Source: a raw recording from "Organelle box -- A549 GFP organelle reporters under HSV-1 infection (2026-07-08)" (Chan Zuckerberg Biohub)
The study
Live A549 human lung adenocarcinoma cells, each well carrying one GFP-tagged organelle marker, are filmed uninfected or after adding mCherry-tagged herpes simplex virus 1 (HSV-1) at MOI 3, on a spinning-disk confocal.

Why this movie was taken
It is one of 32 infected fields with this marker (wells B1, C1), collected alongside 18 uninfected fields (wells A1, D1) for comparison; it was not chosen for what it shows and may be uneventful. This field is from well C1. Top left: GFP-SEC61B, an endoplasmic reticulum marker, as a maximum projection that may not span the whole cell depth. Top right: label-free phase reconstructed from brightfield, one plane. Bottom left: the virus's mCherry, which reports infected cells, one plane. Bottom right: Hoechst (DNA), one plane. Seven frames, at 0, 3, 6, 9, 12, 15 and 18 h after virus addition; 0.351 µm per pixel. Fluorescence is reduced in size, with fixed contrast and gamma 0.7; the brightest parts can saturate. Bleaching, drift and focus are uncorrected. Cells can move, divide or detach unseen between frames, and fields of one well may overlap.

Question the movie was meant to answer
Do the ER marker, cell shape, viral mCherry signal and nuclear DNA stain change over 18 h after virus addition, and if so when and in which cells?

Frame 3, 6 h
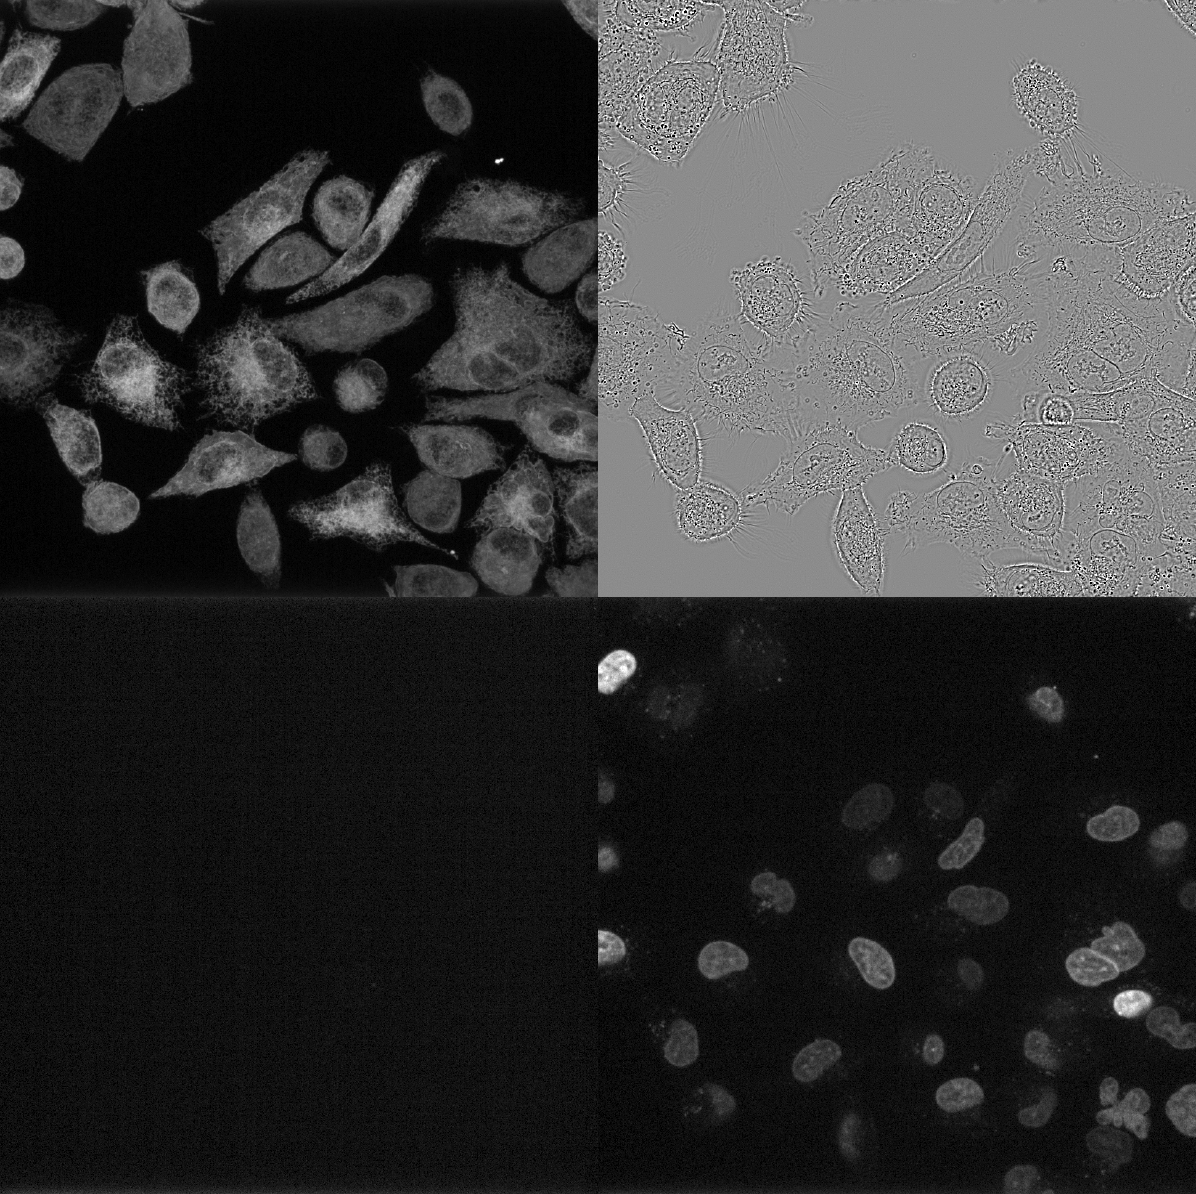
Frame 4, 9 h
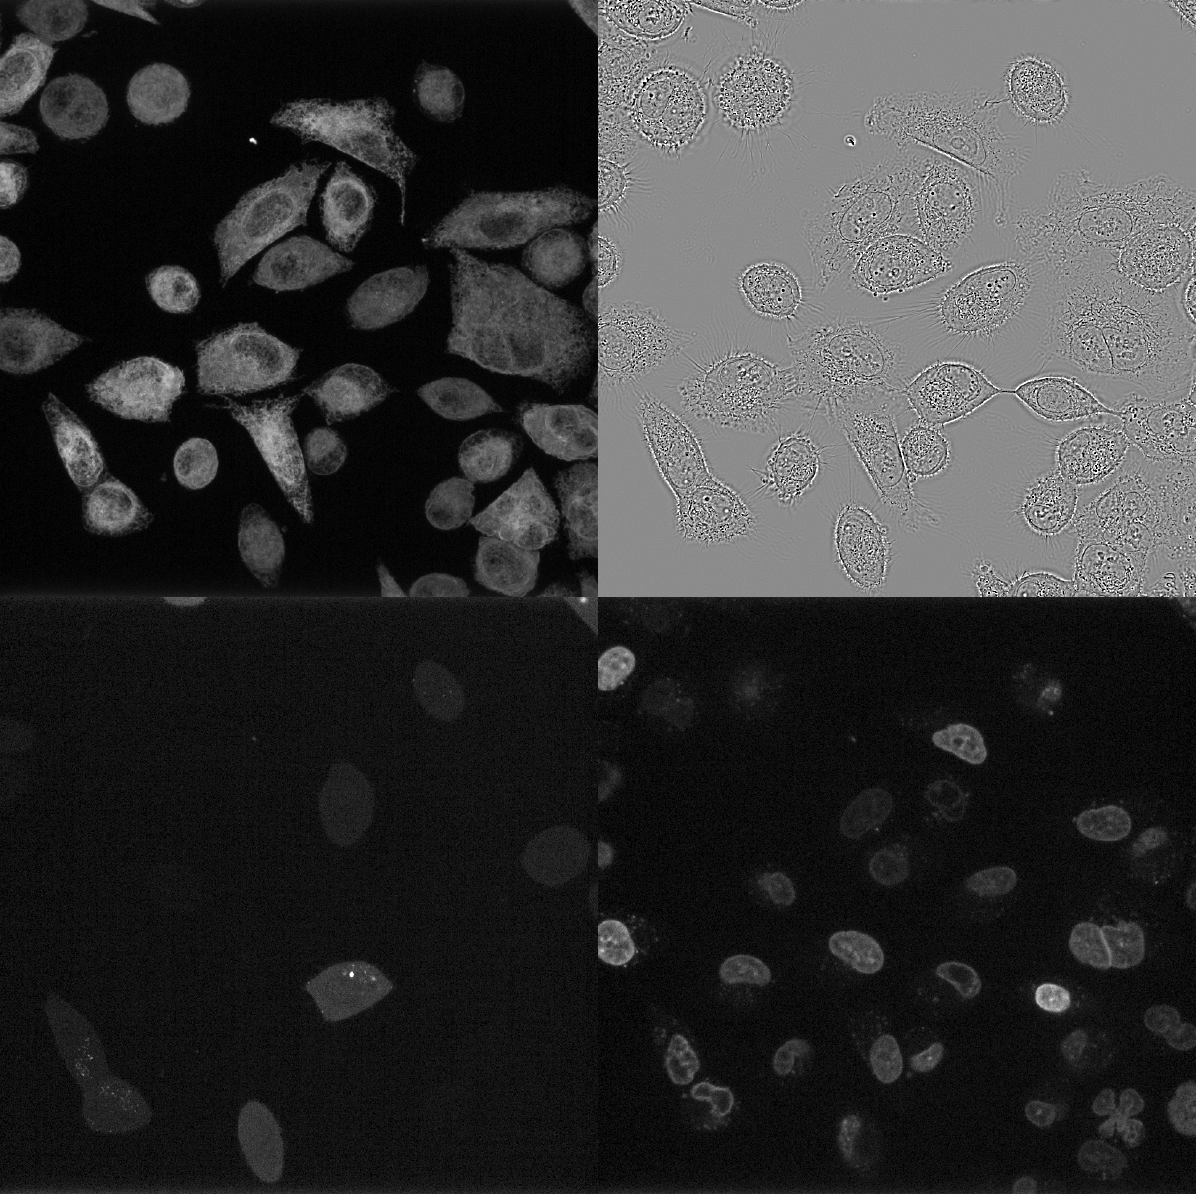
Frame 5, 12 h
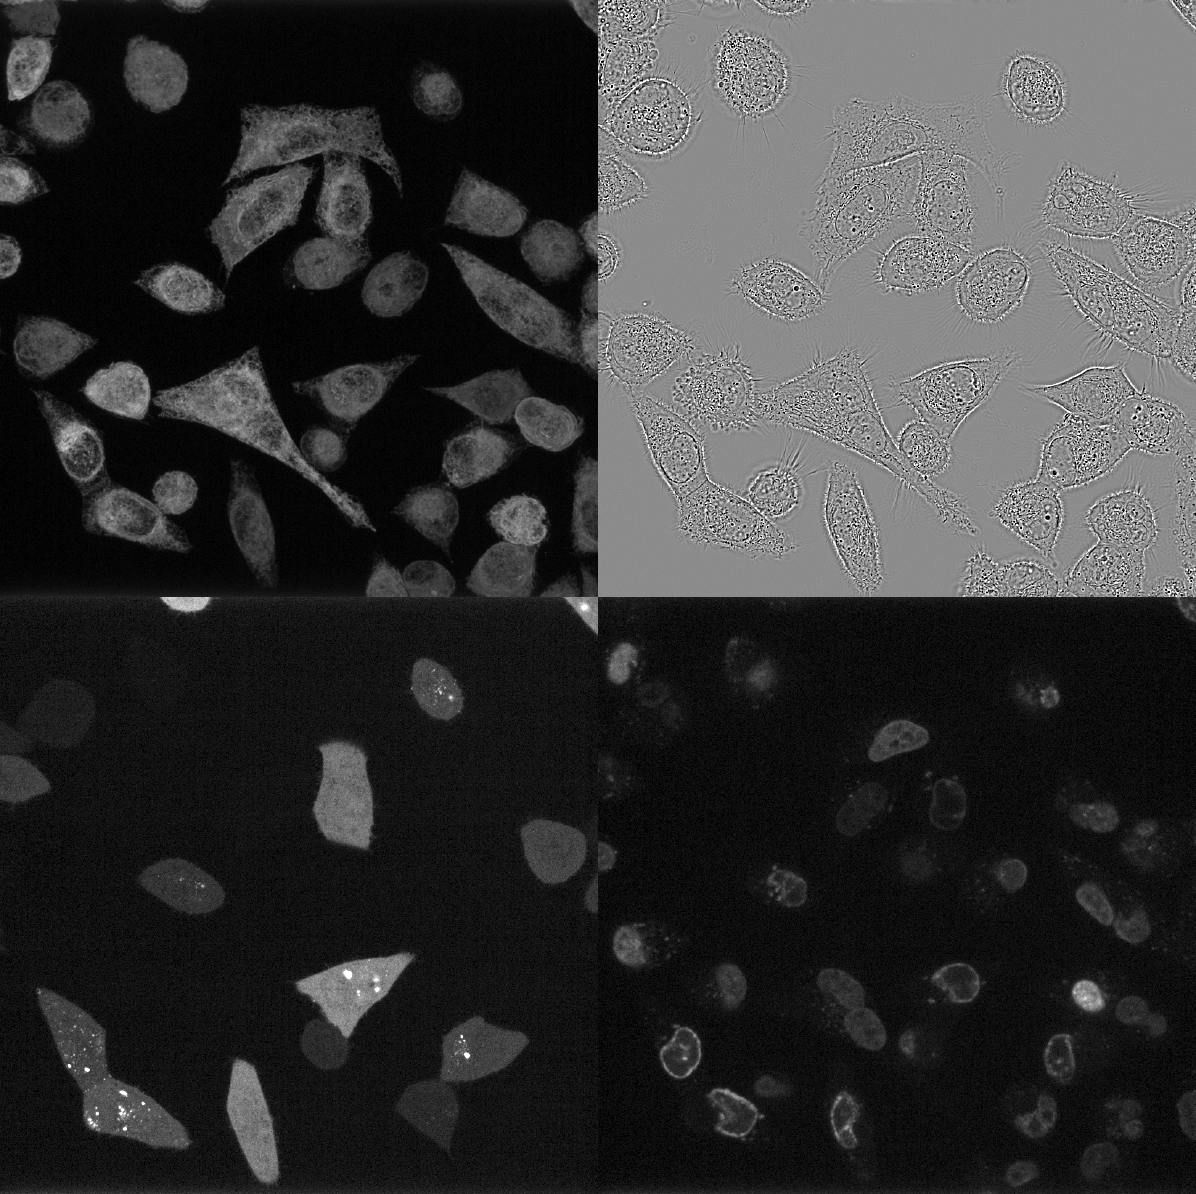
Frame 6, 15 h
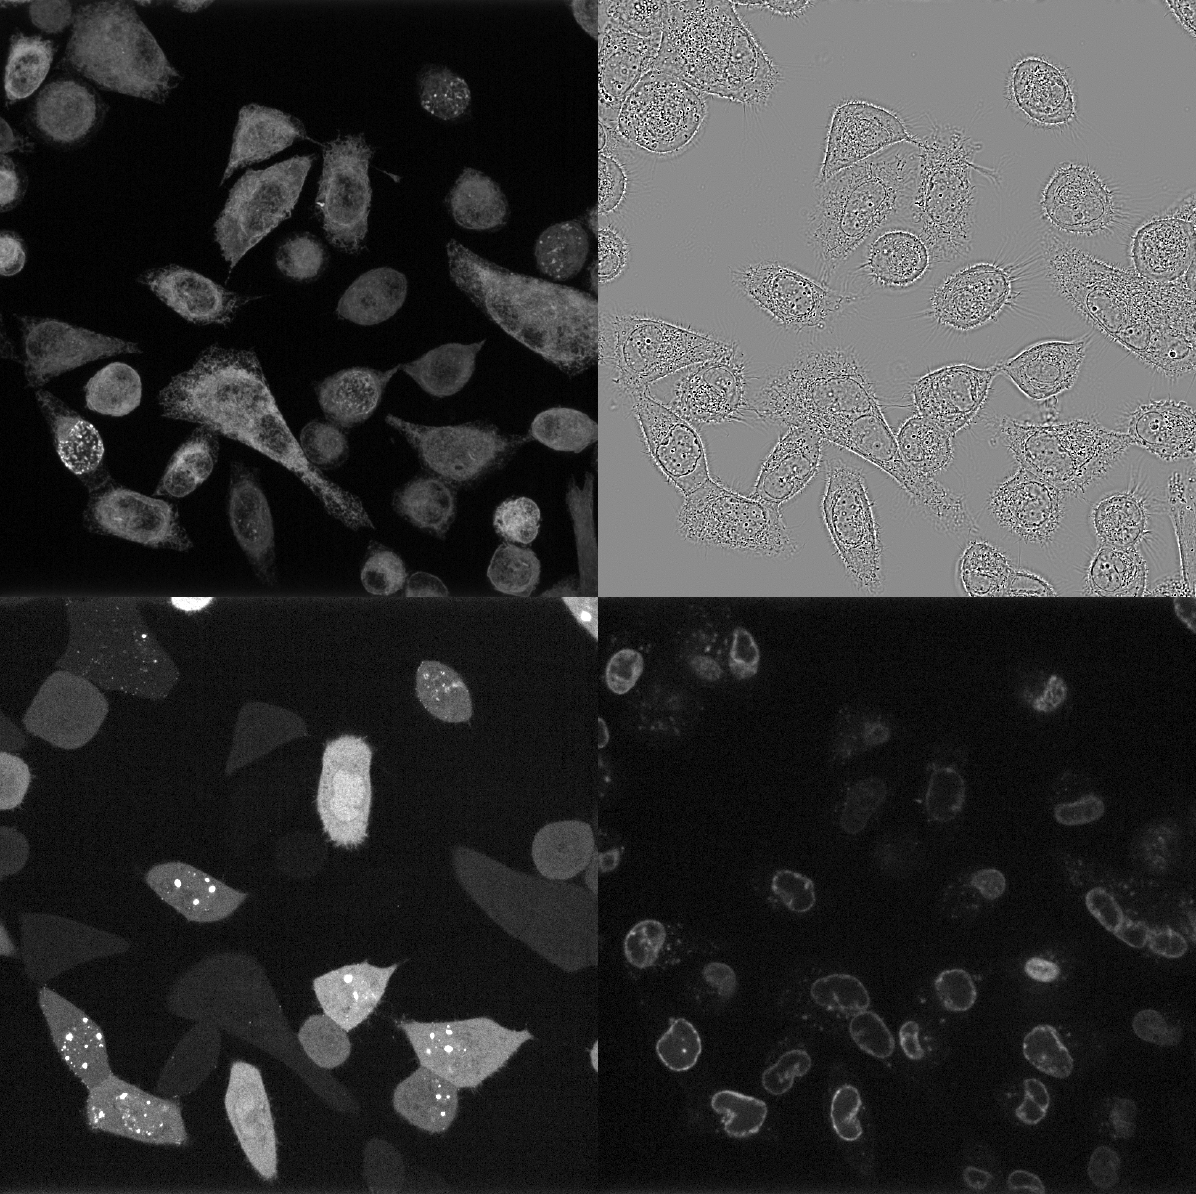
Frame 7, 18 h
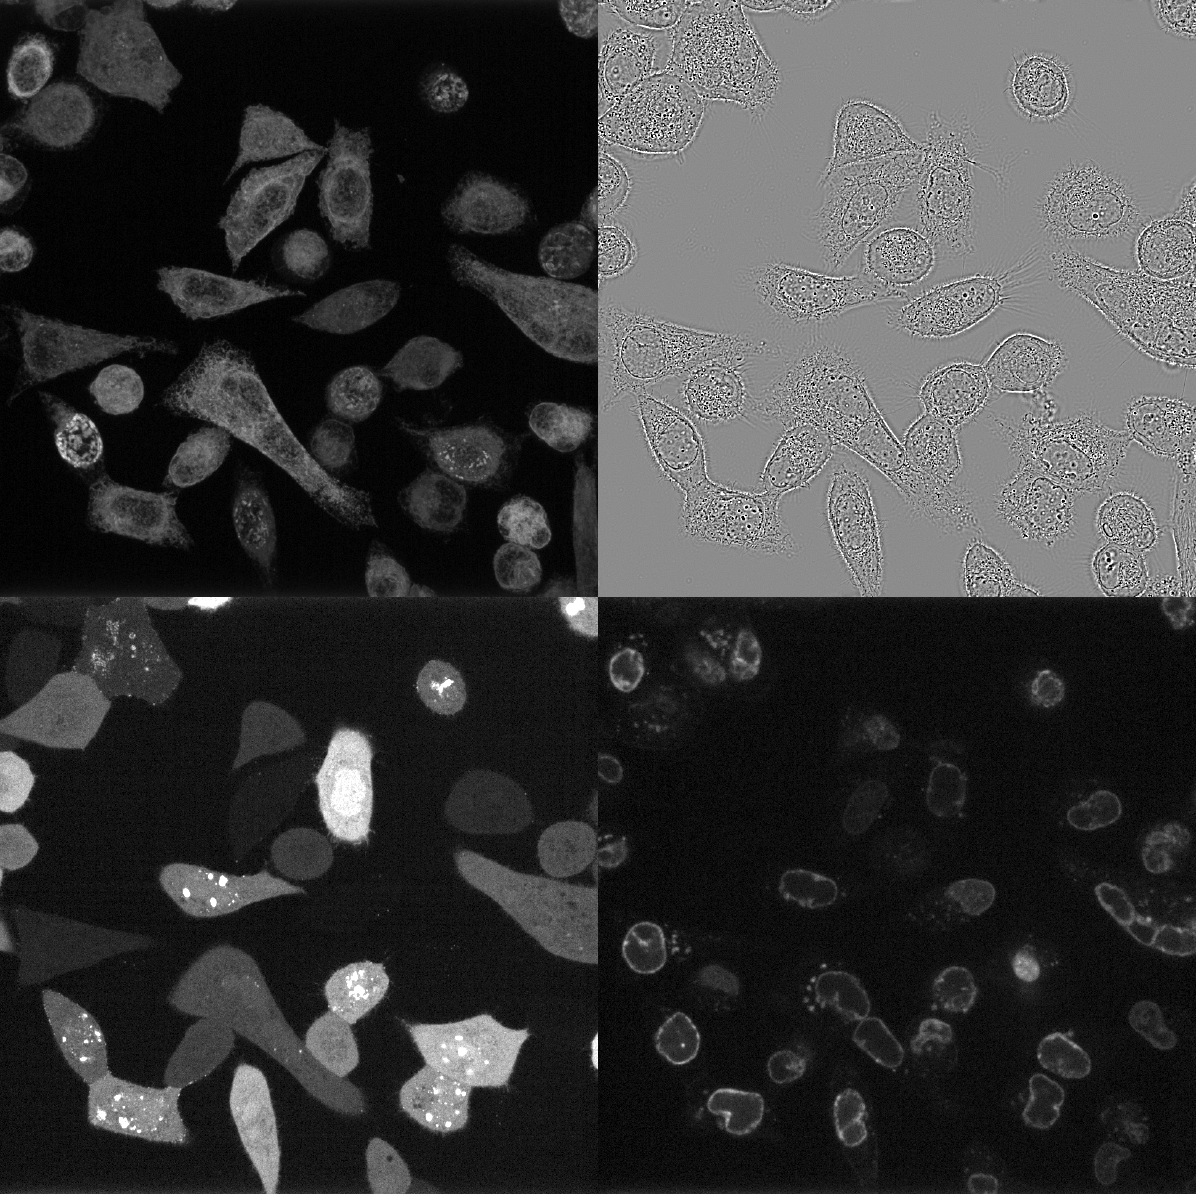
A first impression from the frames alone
The ER membrane marker SEC61B gathers into bright spots over only some late-infected nuclei, independently of reporter level or mCherry bodies. Seen: at 15 h SEC61B forms discrete spots over several infected nuclei. At 18 h they coarsen in the joined-pair cell, multiply in the slender cell, and appear in another cell. The brightest mCherry cell has none, while the slender cell and a round cell without mCherry bodies do, so channel crossover or simple viral load does not explain them. Known: HSV-1 capsids leave the nucleus by budding at the inner nuclear membrane, which is continuous with the ER. Inference: the spots could be nuclear-envelope infoldings or proliferations where SEC61B-bearing membrane accumulates, translocon aggregates, or stacked ER above the nucleus. A membrane state that switches on late in only some cells is the clearest specific ER change here.

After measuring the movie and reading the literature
ER marker forms spots over late herpes-infected nuclei
By 18 hours after herpes virus was added, 12 of 99 nuclei in four infected fields, and none of 66 in two uninfected fields, had a normally spread-out ER protein gathered into bright spots over the nucleus; what the spots are is untested.

The tests that would identify these spots cannot be run on this movie. GFP is a maximum projection, there is no lamin, capsid or second ER label, and only six of 50 fields were opened. What follows establishes a pattern, not a cause.

SEC61B marks the whole ER: in the two uninfected fields it stays a cytoplasmic net with a nuclear rim. In the infected main field, from 15 h, several mCherry-positive cells carry bright SEC61B spots over the nucleus. The first reader's cells are mostly right, and one was missed.

At 18 h the contrast score is passed by 14/100 infected nuclei, 12/99 after removing a split nucleus and an atypical dim cell by eye, against 0/66 uninfected. Three of four infected fields contribute; field_C_1_9 has only sub-threshold cases. The cut-off was set after seeing the data, and at field level (3/4 against 0/2) the sample is too small for significance. Spot contrast ends at the Hoechst edge, and spots do not follow mCherry or Hoechst, so crossover is unlikely.

Eight spotted nuclei were tracked. The brightest nuclear signal rose in seven. Perinuclear SEC61B fell by more than half in five, stayed low in two and rose in one. Mean nuclear SEC61B rose in only two. Movement of marker from cytoplasm to nucleus is therefore not shown, and unspotted infected cells lose cytoplasmic signal too. True coarsening, fewer and larger spots, was seen in three of eight; others multiplied.

Among 87 mCherry-positive nuclei, reporter level (rho 0.14) and mCherry bodies (rho 0.08) do not predict spotting, though a weak level relation appears over all nuclei. Infection age is not a significant predictor (p=0.14; early against late onset 9/43 and 5/44), despite 6/18 in cells first positive at 9 h. A late "switch" is inference.

Could processing have produced it? Gamma and fixed contrast apply equally to controls, and saturation is negligible. Projection cannot create spots in infected cells only, but it can lay cytoplasmic ER over the nucleus, so surface, intranuclear and overlying spots look alike. Hoechst is one plane, so the footprint is approximate. Three-hour sampling hides how spots form.

The likeliest reading, about even odds, is membrane accumulating at the nuclear envelope. ER compression around the HSV-1-infected nucleus is known (review; original unavailable). Nuclear-envelope puncta are known for egress and ESCRT proteins, and VAPA puncta in KSHV. Calnexin neither joined CHMP4B puncta nor changed its envelope ratio, and one tomography study saw no dramatic nuclear deformation. Left as new: discrete SEC61B spots in a minority of infected cells, followed live. Protein clusters, overlying ER and sick-cell ER remain open; the archive's 3D stacks could decide between surface and infolding.

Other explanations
1. Known HSV-1 compression of ER around the nucleus, with stacked cytoplasmic ER above or below it flattened onto the nucleus by the maximum projection. For: cytoplasmic marker falls in infected cells generally. Against: compression alone does not predict separate spots. About 20%.
2. SEC61B-GFP or translocon protein clusters in a normal envelope, including a tag or overexpression effect that needs infection. Only one ER reporter is shown; cannot be excluded. About 18%.
3. ER vesiculation in dying or rounding cells. Uninfected rounded, mitotic and dying cells show different, larger blobs and several spotted cells are flat or spindle-shaped, but viability was not scored and rounded cells were not counted. About 10%.
4. Crossover, focus or saturation. Correlations near zero, spots in cells without mCherry bodies, negligible GFP saturation. About 2%.

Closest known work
Nearest opened: PMC8146395 (review, opened), describing Maeda 2017: HSV-1 compresses the ER around the nuclear envelope, with UL34 needed. Same virus and destination. Left as new: discrete spots in a minority of cells, followed live. Maeda 2017 itself (PMC5446647) was not available, and its figures may already show spots.
PMC9262197 (opened): cites ER condensation at the nuclear rim; itself finds no dramatic change of nuclear morphology in infected U2OS cells, which counts against large infoldings.
PMC6107581 (opened): HSV-1 CHMP4B/NEC puncta at the nuclear rim, not associated with calnexin; infoldings on CHMP4 depletion.
PMC6406291 (opened): VAPB envelope:ER ratio rises 1.18 to 1.80, calnexin's does not.
PMC9892522 (opened): DDX3X speckles at the rim; herniations on depletion.
PMC12548478 (opened): VAPA puncta and tubules through KSHV-infected nuclei; nearest in appearance, different virus and marker.
PMC8412291 (opened): wild-type HSV-2 NEC is smooth at the rim, deformed in mutants or overexpression.
PMC6904874 (opened): HCMV UL148 gathers ER proteins into cytoplasmic bodies.

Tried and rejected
Peak counts per nucleus did not separate infected from uninfected. Reporter level and mCherry bodies: no significant relation within mCherry-positive cells; weak level relation over all nuclei. Infection age: not significant. Cut-off 0.22 gives 21/100 vs 1/66 at 18 h, with false hits at all times; 0.28 gives 14/100 vs 0/66 at 18 h but 4/98 vs 0/64 (p=0.15) at 15 h. Spot/Hoechst anticorrelation: none. Spot area is unreliable in unspotted frames, where it takes in broad ER. "SEC61B drains from the cytoplasm into the spots", in my first draft, is withdrawn: 5/8 for ring loss, 2/8 for nuclear mean gain. General coarsening is withdrawn: 3/8. PMC5676043: passages read describe nuclear proteins only. Not run: whole-cell GFP budget, viability scoring, blind scoring, the other 44 fields.

